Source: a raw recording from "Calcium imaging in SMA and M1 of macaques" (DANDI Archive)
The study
Rhesus macaques received AAVs expressing the calcium indicator GCaMP6f, mainly in projection neurons, in deep layers of the supplementary motor area (SMA) or primary motor cortex (M1). Neurons were imaged through an implanted gradient-index lens with a head-mounted one-photon miniscope while the awake animals rested or reached to touchscreen targets for reward. The collection was made to compare activity between rest and reaching, and to test for synchronous or sequential activity.

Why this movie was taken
It is one of many recordings, here M1 of awake male macaque V, 4 years old, in a reaching session; reach times are not in the file. Left: raw fluorescence, mostly out-of-focus glow. Right: same field, local dF/F above each pixel's 25th percentile, diffuse background removed, asinh scale from 0 (black) to +3.3% (white). GCaMP6f brightens as calcium rises with firing; fine speckle is noise, and tissue movement can outline vessels or steady spots. Raw imaging 10 Hz; 2 frames averaged, so 150 frames about 0.2 s apart, 0 to 29.8 s. Pixels binned 4x4; no motion or bleaching correction stated; spatial scale not recorded; view may be rotated or mirrored. The excerpt was placed around one randomly chosen event in the authors' table.

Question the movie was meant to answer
Which M1 neurons, if any, change their calcium signal during this part of the session, when, and together or separately?

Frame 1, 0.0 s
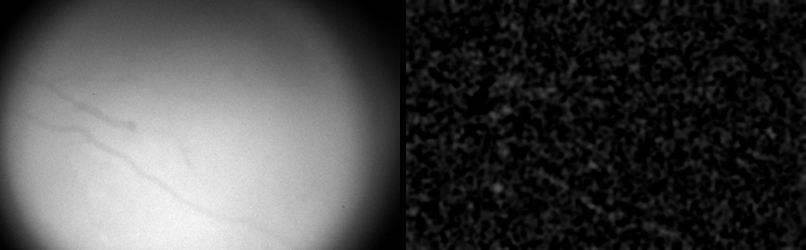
Projection neurons deep in this macaque's motor cortex are close to a low-calcium baseline, with at most one cell modestly active. These cells carry motor commands out of M1, many toward the brainstem and spinal cord, and receive input from premotor areas, thalamus and neighbouring neurons. When one fires, voltage-gated channels admit calcium, which binds GCaMP6f and brightens it. In other preparations the indicator rises within about a tenth of a second and decays over several tenths or longer, so a burst outlasts its spikes and single spikes may be missed.

The raw glow is pooled fluorescence from somata and neuropil at many depths, crossed by vessels that stay dark because haemoglobin absorbs the light. Against it, one compact, roughly round spot beyond the lower vessel stands slightly above the noise, probably a soma with residual or weak activity. Fainter patches beside the upper vessel are less convincing, and a weak streak along the lower vessel is better explained by slight tissue displacement than by firing.

The recording asks which neurons depart from this baseline while the animal is in a reaching session, and whether they do so together, in sequence or independently. Without reach times, no transient can be tied to a movement.

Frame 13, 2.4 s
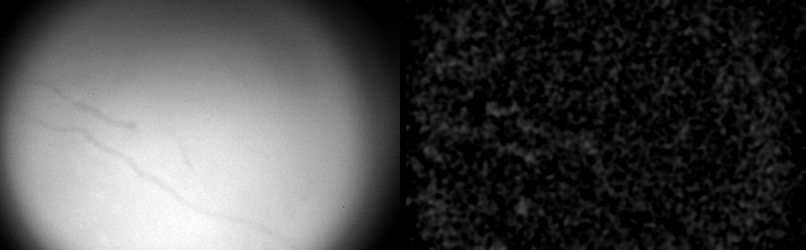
One neuron beyond the lower vessel produces a single calcium transient while most of its neighbours stay near baseline. It is a different cell from the spot noted at 0.0 s: it lies farther from the vessel, and the vessels have not shifted enough to explain the offset. The earlier spot is gone by 0.4 s, so its brief signal remains unconfirmed.

The new soma is visible by 0.4 s, strongest at about 0.8–1.0 s, weaker but still compact through 1.6 s, and only a faint patch by 2.4 s. Its signal takes nearly two seconds to halve, whereas GCaMP6f after a five-spike burst in mouse hippocampal neurons halves in about 0.3 s [PMC5138832]. Probably the main burst is followed by sparser spikes that keep admitting calcium while pumps and buffers clear it, although slow clearance in this cell would look similar. The spike count cannot be read from this.

A weak spot over the short central vessel around 1.6 s could be a second cell, but tissue movement is as likely, as it is for the streak and recurring patches along the upper vessel. No convincing co-activation is seen.

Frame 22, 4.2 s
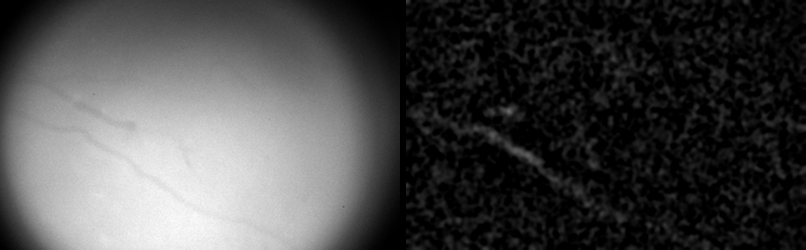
The cortex is nudged under the lens around 3.0 s, and the lower vessel then absorbs less light for over a second, with no convincing new neuronal firing. From 3.0 s a continuous band follows the lower vessel and persists through 4.2 s, while shorter streaks appear along the upper and central vessels around 3.0–3.2 s. The brief common step fits tissue movement, with absorbing blood sliding off pixels it had shaded. By 3.8–4.2 s, however, the vessel is back in place near its bend yet remains about a fifth less dark and slightly narrower, while the upper vessel keeps its usual darkness. That points to a local change, probably less blood in this stretch through gentle compression or narrowing, or a small tilt in focus. Breathing, posture or a reach could strain the tissue this way, though none was recorded.

The compact spot at 3.0 s lies on the central vessel and becomes a streak along it by 3.2 s, making movement the likelier reading of the 1.6 s spot too. A patch at the upper vessel at 4.2 s could be a soma, but its position keeps it ambiguous. The neuron that fired earlier has faded close to the noise by 3.0 s, consistent with calcium clearance.

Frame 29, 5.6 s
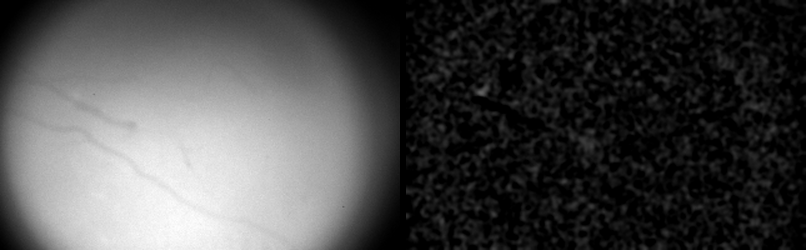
A neuron beside the upper vessel probably fires weakly here, while the lower vessel regains its usual absorption. The band along the lower vessel breaks up through 4.8 s and is nearly gone by 5.2–5.4 s, as expected if blood refills that stretch or the focus returns. At 5.6 s the upper vessel instead becomes a dark strip, about a tenth darker than usual with no clear sideways step of the tissue. More absorbing blood there, or a slight displacement, could explain it.

The 4.2 s patch on the upper vessel is lost by 4.4 s, weakening its reading as a soma. Another compact spot, farther along that vessel and just off its course, appears at 4.4 s, is clearest at 4.6 s, stays weakly lit, then strengthens again at 5.6 s. It also rises in the raw glow and holds its place for more than a second while the lower vessel recovers, so repeated spikes in a soma are more likely than an edge artefact, although the neighbouring dark strip keeps some doubt at 5.6 s. The brief 5.4 s spot lies on the central vessel and remains suspect.

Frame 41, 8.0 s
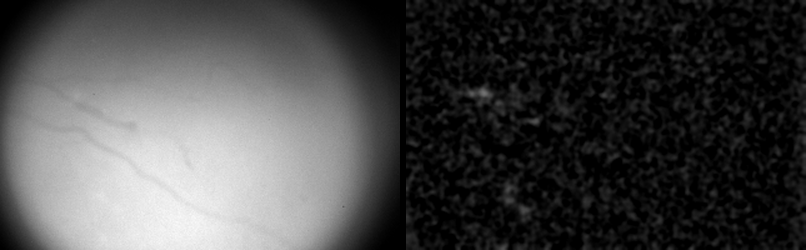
A neuron beyond the lower vessel probably fires a short burst here, just as the cortex shifts again under the lens. Through 6.8 s the tissue had settled: the dark strip had gone and no cell stood out apart from a faint glow cut by the field's edge near 6.2 s. By 7.2 s a rounded patch appears well clear of the vessels, stays compact at 7.6 s and breaks into weak remnants by 8.0 s. That fast onset, with half the signal lost in well under a second, suits calcium entry followed by clearance. Both long vessels are outlined at 7.2 s, so a displaced steady spot could contribute, but the patch outlasts the lower vessel's outline, favouring firing. It is a different cell from the one active at 0.4 s, which lies more than a soma's width farther from the vessel.

The upper vessel's streak thickens at 7.6 s, still probably movement. The compact spot at 8.0 s lies where the 5.6 s spot did, now without the long dark strip, strengthening the case for a soma there. Co-activation remains unproven. The animal may have moved as M1 fired, but no behaviour is recorded.

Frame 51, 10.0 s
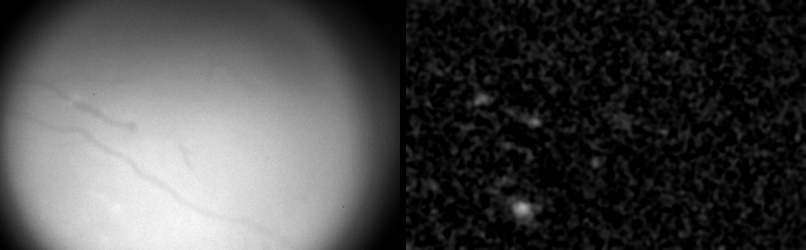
M1 neurons are recruited in two successive pairs. At 8.2 s the cell at the upper vessel's edge surges in the same frame as the neuron well beyond the lower vessel, which sits where the 0.4 s transient was and is probably that cell firing again. The edge cell peaks at 8.4 s with a bright point in the raw glow and thin processes that cross the vessel's course, then fades slowly through 10.0 s. Calcium entry explains this better than displacement. The 8.0 s spot lies slightly off this soma, so a close neighbour may have fired just before it. One faint 8.0 s "remnant" lies at the other cell's site and was probably its onset.

A neuron beyond the central vessel and a small cell between the first pair's far member and the lower vessel then fire almost identically: both rise by 9.2 s, peak at 9.4 s and lose half or more of their signal by 9.8 s. They are far apart and clear of the vessels, so shared input is plausible, although one match could be chance. A dark strip along the lower vessel at 9.6 s follows their peak.

By 10.0 s the neuron well beyond the lower vessel brightens past its first peak, probably a second burst adding calcium before the first has cleared.

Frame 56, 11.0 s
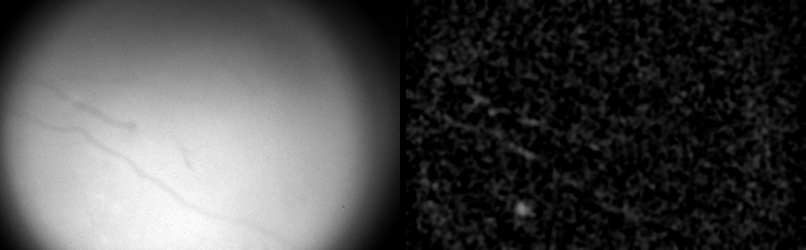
One M1 neuron, the cell well beyond the lower vessel, is clearing calcium after its second burst, while the others fall quiet. Its soma is brightest around 10.0–10.2 s, then dims gradually but is still distinct at 11.0 s. It stays compact and in place while the vessel outlines change, and it also shows faintly in the raw glow, so this is firing rather than displacement. The pair that fired at 9.4 s lost half its signal within about 0.4–0.7 s, so GCaMP6f can report fast clearance in this field. The slower fall here therefore suggests a few further spikes, or unusually slow calcium removal in this cell.

The neuron beyond the central vessel is lost by about 10.4 s, and the small neighbour nearer the lower vessel also fades. Their signals therefore overlap the sustained cell's only briefly.

The upper vessel is outlined at 10.2 s and the lower from 10.6 s, because the tissue remains slightly displaced. The upper-vessel focus still compact at 10.4 s is the edge neuron clearing calcium from its 8.4 s burst. By 11.0 s it is weak enough to merge with streaks along the vessel. The brief 10.8 s patch follows the central vessel and is probably movement.

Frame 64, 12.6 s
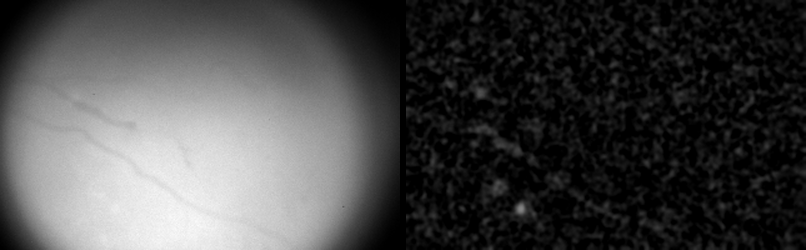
The M1 neuron well beyond the lower vessel keeps firing, and two other cells probably join in briefly. The first soma stays compact and bright from 11.0 to 12.6 s instead of fading into the noise, with a small rise at 12.0 s. Further spikes are probably replacing calcium as pumps remove it.

A neighbour between it and the lower vessel emerges faintly at 12.0 s and is distinct from 12.2 to 12.6 s. It sits where the 0.0 s spot was and about a soma's width from the small cell of 9.4 s, so several expressing neurons probably lie close together here. The lower vessel's band was present well before this onset. From 11.4 s that vessel is mostly just less dark rather than shifted, so displacement is an unlikely cause of the new spot.

A compact spot beside the upper vessel also returns at 12.0 s, peaks at 12.2 s and lasts weakly through 12.6 s. It matches the 4.6 and 8.0 s site, just off the edge neuron's soma, and rises without that neuron's processes, so it is probably a separate cell. The near-common timing at 12.0–12.2 s could reflect shared input, but one overlap does not establish synchrony. The 11.8 s patch follows the central vessel and is probably movement.

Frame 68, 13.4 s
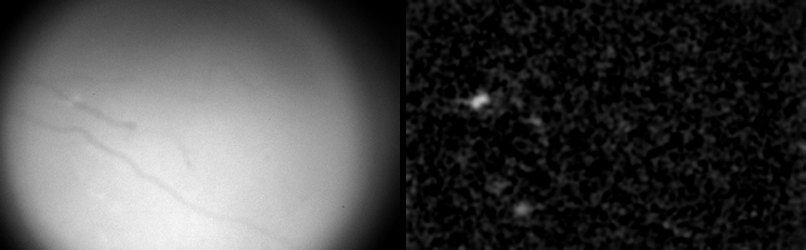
The neuron at the upper vessel's edge fires a second strong burst. Its signal is weak at 13.2 s, then rises sharply to the brightest compact focus so far at 13.4 s, with a matching bright point in the raw glow. Calcium entry through channels opened by spiking fits this rapid, local rise better than displacement, which earlier produced weak streaks along the vessels. The tails beside the soma repeat those of the 8.4 s burst, so they are probably its own processes filling with calcium. The soma sits clearly off the 12.6 s spot, which was probably a neighbour.

Before this, the cell on the far side of the central vessel, the one that fired at 9.4 s, peaks again at 13.0 s and is lost by 13.4 s, suggesting another brief burst, this time without its small 9.4 s partner. The sustained neuron beyond the lower vessel dims but stays distinct, while its neighbour weakens irregularly. The two onsets are staggered by a few tenths of a second, so these cells overlap without firing in unison; a single ordering does not establish a sequence.

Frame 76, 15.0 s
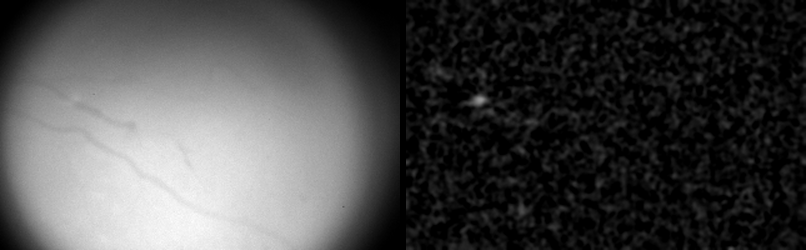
The M1 neuron at the upper vessel's edge finishes its burst and begins clearing calcium, while a third cell fires briefly. The first peaks at 13.6 s, then dims steadily but remains distinct at 15.0 s, halving in about 1.4 s. Its signal lies across the vessel's course rather than along it, further evidence for firing over displacement. The fall is slow for GCaMP6f even in the raw glow, so a few later spikes may be adding calcium, or this cell may clear it slowly. The elongated shape repeats from its 8.4 s burst and probably reflects a soma with processes.

The third cell, in vessel-free tissue beyond the central vessel, is clear at 14.0 s, weaker at 14.4 s and lost by 14.8 s, as after a short burst; it is at the site that fired at 9.4 and 13.0 s. The sustained neuron beyond the lower vessel fades almost into the noise by 15.0 s, probably as its firing eases, and its neighbour is lost by 13.6 s. Three cells thus overlap around 14 s, but their different onsets and durations argue against a single synchronous burst. A faint patch farther along the upper vessel remains ambiguous.

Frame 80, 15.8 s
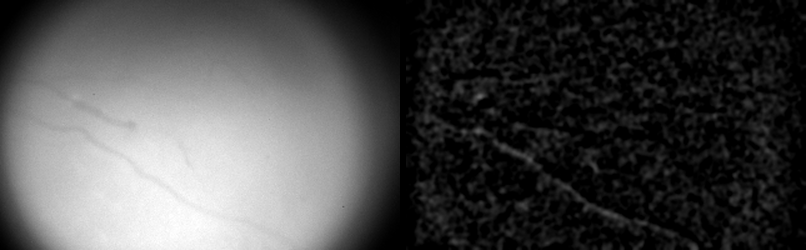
The burst neuron at the upper vessel's edge has almost finished clearing its calcium, and the cortex then shifts abruptly under the lens. Its soma shrinks and dims from 15.0 to 15.6 s, about two seconds after its peak, as expected if spiking has stopped and pumps are removing calcium while GCaMP6f unbinds it. The small remnant at 15.8 s sits beside a dark patch, so it may now owe as much to displacement as to residual calcium.

The sustained neuron beyond the lower vessel leaves a weak patch through 15.4 s and is then lost in the noise, so no renewed burst is evident.

Within 0.2 s the lower vessel is outlined along almost its whole visible length, with weaker streaks near the upper one. Absorbing blood moving aside explains this better than many neurons firing in a line. Brief spots at 15.2 s lie on or beside the vessels and are not convincing cells.

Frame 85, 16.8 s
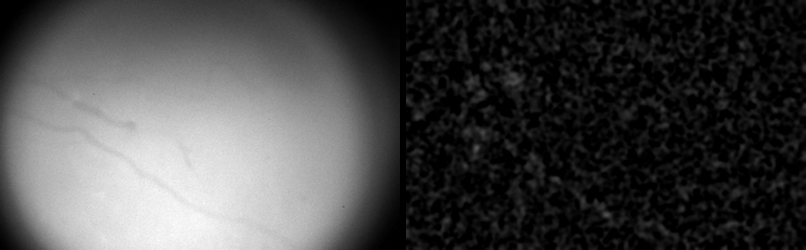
Two M1 neurons probably fire brief bursts almost together as the cortex settles after its shift. One lies just beyond the lower vessel, the other in tissue well past the upper vessel. Both are absent at 16.2 s, appear at 16.4 s, and weaken in place through 16.8 s. That fast rise and short fall suit a few spikes followed by calcium clearance, unlike the earlier cells' sustained firing. The broader, softer patch past the upper vessel may be a cell out of focus, or neuropil.

The lower vessel's outline fades from 15.8 s and is nearly gone by 16.6 s while both signals persist, favouring firing, although movement at 16.4 s could contribute. Their onsets fall within one 0.2 s frame, so this is the best candidate so far for shared input, but one coincidence does not establish synchrony.

The burst neuron's site at the upper vessel also strengthens slightly at 16.4 s, but its remnant never fully vanished, so renewed spiking is uncertain.

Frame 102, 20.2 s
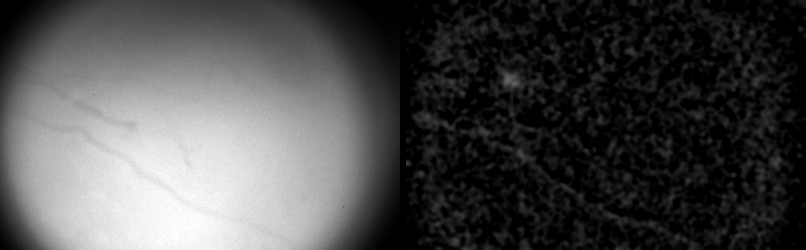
One M1 neuron, in the tissue well past the upper vessel, fires a much stronger burst. Its site matches the soft patch of 16.4–16.8 s, which is gone by 17.4 s, returns weakly at 18.0 s and is lost again at 18.4 s. By 19.0 s the cell is clearly bright, it peaks near 19.4 s, and it stays compact at 19.6 s. A focus that stays in place this long favours a soma over neuropil, and suggests repeated spikes kept calcium entering. The weak 18.0 s signal may be a few earlier spikes, although the upper vessel's tip is faintly outlined then, so movement could contribute.

By 20.2 s the soma is dimmer, as expected when clearance overtakes entry. The cortex is also shifting: the lower vessel is outlined and the upper vessel's tip turns dark, so part of that dimming could be displacement.

The cell just beyond the lower vessel, its 16.4 s partner, shows no matching burst, which weakens the case for consistent coupling between the two. The earlier sustained neuron, farther beyond that vessel, brightens only slightly from about 19.4 s, perhaps a few spikes.

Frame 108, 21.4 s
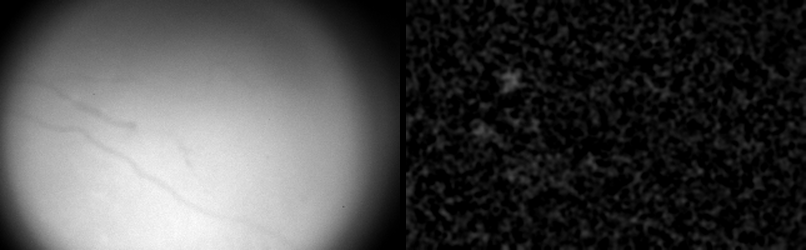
The M1 neuron well past the upper vessel adds to its burst, then begins clearing calcium. Its soma brightens from 20.2 s to a compact peak near 20.6 s, then dims in place through 21.4 s. Renewed spiking probably admitted more calcium before pumps and buffers overtook entry. The 20.2 s dimming was therefore not the start of lasting clearance. Displacement may have contributed to it, since the lower vessel's outline is largely gone by 20.4 s, just as the cell recovers. The signal stays put through a faint return of that outline at 20.8 s, supporting firing as its main cause.

A weak patch near the bend of the lower vessel flickers at 20.4 s and again at 21.4 s, so motion there remains likely. A diffuse glow just beyond that vessel at 21.2–21.4 s could be neuropil or an out-of-focus cell. Neither shares the bright neuron's time course, so it appears to fire largely alone among the resolved cells.

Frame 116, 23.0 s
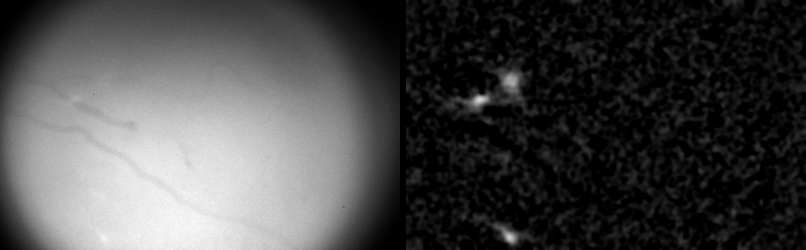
Three M1 neurons now fire together, the strongest co-activation so far. The cell well past the upper vessel first clears its earlier calcium, becoming barely detectable by 22.0–22.2 s, so this is a new burst. It is faint at 22.4 s, distinct by 22.6 s and brightest at 23.0 s. A third cell, far beyond the lower vessel, emerges faintly at 22.6 s and strengthens steadily. The neuron at the upper vessel's edge is weak at 22.8 s, then surges by 23.0 s. The far cell lies about two soma widths beyond the earlier sustained neuron, whose site stays dark, so it is a different cell, first seen active here.

Matching bright points in the raw glow at the far and edge sites favour calcium entry, although dark strips along the vessels and a brief 22.8 s patch on the central one suggest some movement. Shared input, perhaps from premotor areas or thalamus, could recruit all three within a few tenths of a second. Yet the first cell fired without them around 20 s, and the edge cell burst without it at 8.4 and 13.4 s, so any coupling is occasional, and no reach time is available to explain it.

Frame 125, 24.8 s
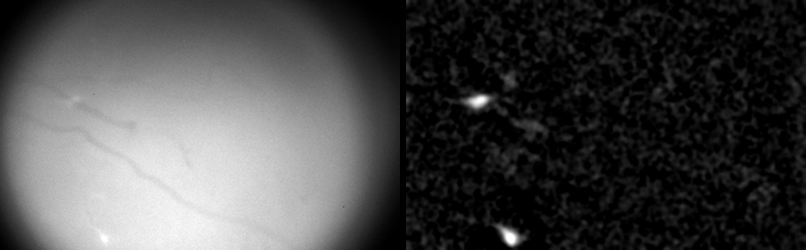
The three co-active M1 neurons now part ways: two keep firing strongly while the third clears its calcium. The cell well past the upper vessel dims from 23.0 s to a faint patch by 24.8 s, as expected if its spiking has stopped. The upper-vessel-edge neuron and the one far beyond the lower vessel instead brighten through about 24.0 s and remain intense at 24.8 s, with bright points in the raw glow. Repeated spikes are probably still admitting calcium. The burst's onset was therefore shared, but its duration was not, so any common input is shaped by each cell's own drive or excitability.

Both active somata show tapering extensions, probably proximal dendrites that fill with calcium as spikes spread back from the soma. By 24.8 s these have shortened while the somata stay bright. Thin processes usually clear calcium faster, which could mean firing is easing.

The weak streak near the upper vessel's tip at 24.8 s follows the vessel and is probably movement.

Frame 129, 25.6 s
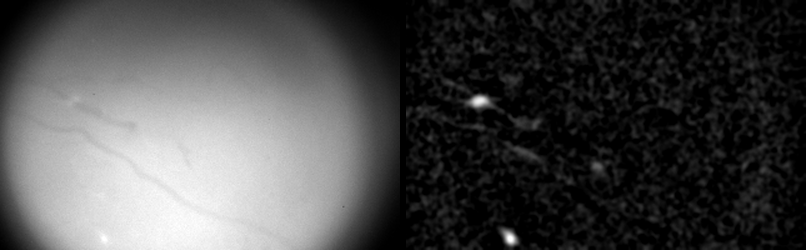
The two persistently active M1 neurons are easing out of their bursts, while the cortex shifts again under the lens. The cell at the upper vessel's edge and the one far beyond the lower vessel stay compact and in place from 24.8 to 25.6 s. In the raw glow the far cell loses roughly a quarter of its signal and the edge cell rather less, a decline the compressed scale partly hides. Calcium from a burst that had fully stopped should probably have fallen more in 0.8 s, so occasional spikes may still be offsetting the pumps. Their similar slow decline could reflect shared drive or simply similar clearance.

The third member of the co-active group remains a faint patch with no renewed burst.

Within the last 0.2 s, stretches of both long vessels become outlined and a spot appears at the end of the central vessel, so displacement explains these better than new firing. The fine lines now flanking the upper soma follow its vessel and cannot be taken as dendrites. Its earlier side processes were different: they crossed the vessel's course and had the same shape as in its 8.4 and 13.4 s bursts. They have now dimmed well ahead of the soma, as thin dendrites would on clearing calcium.

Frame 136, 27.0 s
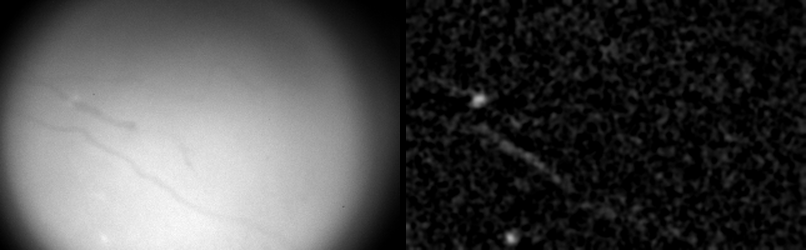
Both persistently active M1 neurons are now clearing their calcium, with no sign of a new burst. The cell at the upper vessel's edge and the one far beyond the lower vessel dim together from 25.6 to 27.0 s, each shrinking to a small, rounder focus, and the far cell's bright point in the raw glow fades to about half. Spiking has probably become sparse or stopped, letting pumps and buffers outpace entry. The fall is still slow for GCaMP6f, so a few late spikes cannot be excluded. Their parallel decline fits a shared loss of drive, but similar clearance rates would look the same.

The third co-active cell's faint patch is lost in the noise by 26.0 s.

The lower vessel remains outlined throughout, but not mainly because the cortex stays displaced. By 26.4–27.0 s it is close to its usual position yet about a fifth less dark and slightly narrower near its bend, as at 3.8–4.2 s. Less blood in that stretch, or a small change in focus, fits better than sideways movement. The upper vessel's outline comes and goes. At 25.8 s the 25.6 s spot stretches along the central vessel, so that spot was probably movement. Breathing, posture or a reach could underlie either change, but none was recorded.

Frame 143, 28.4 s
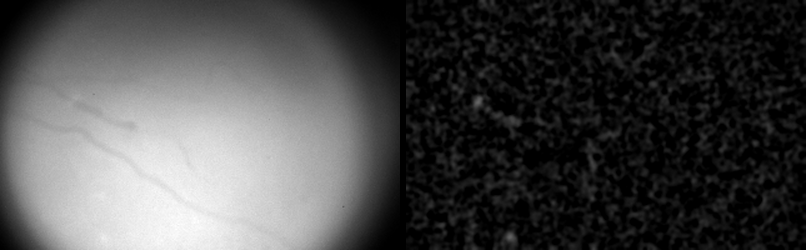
Both persistently active M1 neurons have nearly finished clearing their calcium, so the co-active episode that began near 22.8 s is ending. The cell at the upper vessel's edge holds roughly steady to 27.4 s, then fades to a faint patch by 28.4 s; the one far beyond the lower vessel loses most of its remaining signal after 27.6 s. A few late spikes may have sustained that brief plateau before pumps and buffers prevailed. The two cells outlast the third member of the group by more than two seconds but fade nearly together, which fits shared drive ending, although similar clearance could produce the same match.

The cortex stayed close to its usual position near the lower vessel while they dimmed, and that vessel regained its darkness from 27.2 s, its outline being essentially gone by 28.0 s. Displacement is therefore unlikely to explain the loss. By 28.4 s weak streaks follow the upper and central vessels, suggesting another slight shift; the streak extending from the upper soma cannot be taken as a dendrite. No new neuron convincingly fires.

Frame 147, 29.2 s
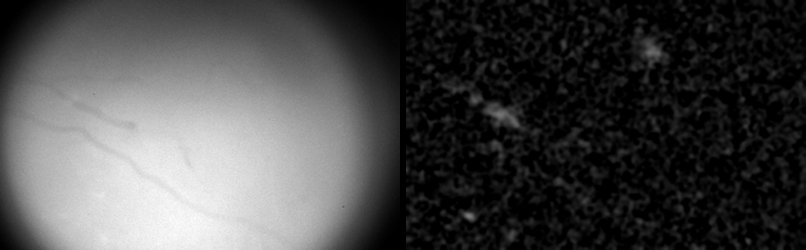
A previously silent M1 neuron probably begins to fire, while the two cells of the long co-active episode go quiet. A soft patch far beyond the central vessel is absent at 28.4 s, clear by 28.8 s, and near its brightest by 29.0–29.2 s. It lies a long way from the cell past the upper vessel, whose site stays dark, so it is a different neuron and not another burst of that one. It is far from the outlined vessels and builds over several frames, which favours calcium entry during repeated spikes. Its slightly diffuse shape could include neuropil or an out-of-focus soma.

The upper-vessel-edge cell and the one far beyond the lower vessel brighten slightly around 28.6 s, then fade to faint remnants by 29.2 s. A few late spikes may have delayed clearance, but the tissue was moving: a spot flashes on the central vessel at 28.6 s. The broad streak at 29.2 s follows the upper vessel, so it is probably displacement too.

A compact spot well beyond the lower vessel, apart from the far cell, appears at 29.2 s. The same site flickered weakly at 20.6–20.8 s, so it could be a small neuron firing briefly, or a steady bright point revealed by movement. The 23 s partners show no comparable burst with the new cell, which appears to act on its own.

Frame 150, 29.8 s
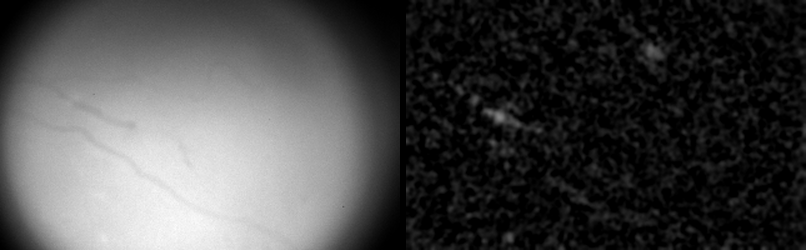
The newly active M1 neuron far beyond the central vessel stays active as the recording ends, with no clear new burst elsewhere. Its signal holds in place from 29.2 to 29.8 s, only slightly smaller at the end, so spikes are probably still replacing much of the calcium that pumps remove.

The possible small neuron well beyond the lower vessel is almost gone by 29.4 s and lost by 29.6 s; a fall that quick for GCaMP6f leaves it unconfirmed. The far cell shows only a flickering remnant.

The upper-vessel streak narrows to a compact focus by 29.8 s, lying on the vessel well away from the edge neuron's soma. Weak firing there is possible, but fine lines still follow that vessel and the lower one is faintly outlined, so displacement remains likely.

Over these 30 s, a small set of M1 neurons fired mostly at their own times, with brief pairings at 8.2 and 9.4 s and one strong three-cell episode from about 22.8 s. Without reach times, none of these patterns can be tied to movement.

